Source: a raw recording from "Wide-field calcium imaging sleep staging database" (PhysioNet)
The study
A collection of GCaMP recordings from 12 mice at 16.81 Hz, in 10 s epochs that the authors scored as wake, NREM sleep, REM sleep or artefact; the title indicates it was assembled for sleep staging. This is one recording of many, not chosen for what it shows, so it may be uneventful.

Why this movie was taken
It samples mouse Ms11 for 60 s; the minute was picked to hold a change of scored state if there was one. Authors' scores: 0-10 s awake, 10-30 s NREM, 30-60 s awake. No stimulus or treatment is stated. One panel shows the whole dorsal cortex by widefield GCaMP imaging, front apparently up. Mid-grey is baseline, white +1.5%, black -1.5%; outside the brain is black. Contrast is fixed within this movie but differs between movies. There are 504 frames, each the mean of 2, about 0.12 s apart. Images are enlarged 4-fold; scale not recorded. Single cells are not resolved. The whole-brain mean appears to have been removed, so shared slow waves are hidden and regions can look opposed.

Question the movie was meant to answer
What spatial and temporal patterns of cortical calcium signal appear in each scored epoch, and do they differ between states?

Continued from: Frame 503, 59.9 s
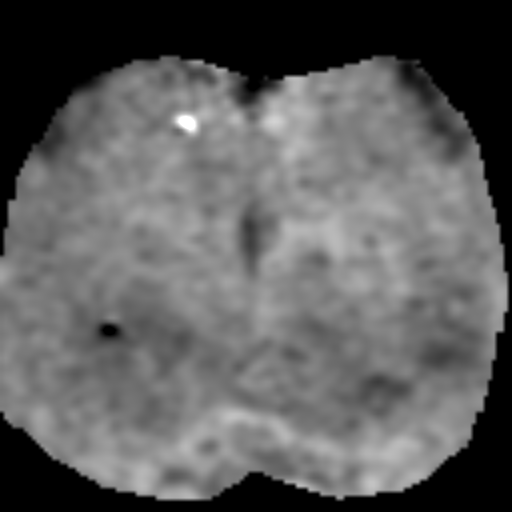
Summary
Cortical areas are coupled through callosal, cortico-cortical and thalamic circuits, and GCaMP reports their pooled neuronal calcium. With the whole-brain mean removed, only departures from shared activity are visible.

Early scored wake was nearly flat. From 5.2 s both frontolateral cortices became active, one for just under two seconds and the other for about four and a half, perhaps with orofacial movement. Shorter paired events followed at 19.4–20.2 s and 29.2–30.2 s in and at the end of scored NREM, and at 44.1–44.4 s and 47.4–48.1 s in wake, with a one-sided event at 35.7–36.1 s. Each of these was preceded by a posterior-margin darkening of a single frame (5.2, 19.4, 29.0, 35.3, 43.9, 47.2 s; weak at 5.2 s). In the five paired events the same hemisphere led by about 0.1–0.3 s, and the midline darkened. Brief movement is therefore probably part of the sequence.

During scored NREM, weak parietal-posterior dips recurred (13.1, 18.3, 20.8, 24.6 s) while medial parietal and retrosplenial cortex stayed relatively high. In later wake, similar dips often extended to lateral patches (37.0, 44–45, 56.3 s), and somatosensory cortex in one hemisphere rose at 40–43 s and, with frontal cortex, at 57.5–58.1 s. Local quieting, activity elsewhere or blood absorption could each produce the dips.

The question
The movie answers the question partly. It shows regional patterns in each scored epoch, but no reliable difference between states. Parietal dips occur in wake (7.4, 30.8, 37.0, 56.3 s) and NREM (13.1, 18.3, 24.6 s). Posterior flashes followed by paired frontolateral bursts also occur in both: 19.4 s lies in the middle of scored NREM, although a brief arousal there cannot be excluded.

Regional contrast across the cortex away from the margins averages 0.12% in early wake, 0.13% in NREM and 0.15–0.17% in later wake, so variation within wake exceeds the difference between states. In single NREM epochs from two other minutes of this mouse, contrast was similar to wake in one and slightly lower in the other. Neither contained a sharp paired burst, while their waking epochs held five and three, so these bursts may be commoner in wake. Slow waves shared across cortex cannot be judged, and so few NREM epochs cannot settle the question.

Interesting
1. A stereotyped sequence recurs: a posterior-margin flash, then one frontolateral site, then its mirror partner. It could be a twitch or jaw movement that shifts the brain while driving orofacial sensorimotor cortex, or largely a motion effect at the edges. Confidence in the sequence is high, in a neuronal origin of the frontolateral part low to moderate. Face video, jaw EMG, EEG and a calcium-independent fluorescence channel would test this.

2. Parietal areas of the two hemispheres rise and fall together (correlation about 0.75 after slow trends are removed, and 0.65–0.83 in three other minutes). Medial parietal cortex often looks relatively high during the dips, but over the whole minute it shows little correlation with them, so fixed opposition is not supported. Confidence in bilateral coupling is high, in its neural rather than blood origin moderate. Correlate the regions before mean removal, with haemoglobin correction, across many bouts and mice.

3. The dips, lateral patches and somatosensory rises are stronger in the hemisphere without the small dark posterior spot: lateral fluctuations there are about twice those opposite, here and in most of three other minutes of this mouse. This could mean lateralised sensory or postural input, but such persistence also fits uneven vessels, window clarity or illumination. Confidence in the asymmetry is high, in a neural cause low. Limb tracking and reflectance imaging in Ms11 and other mice would test this.

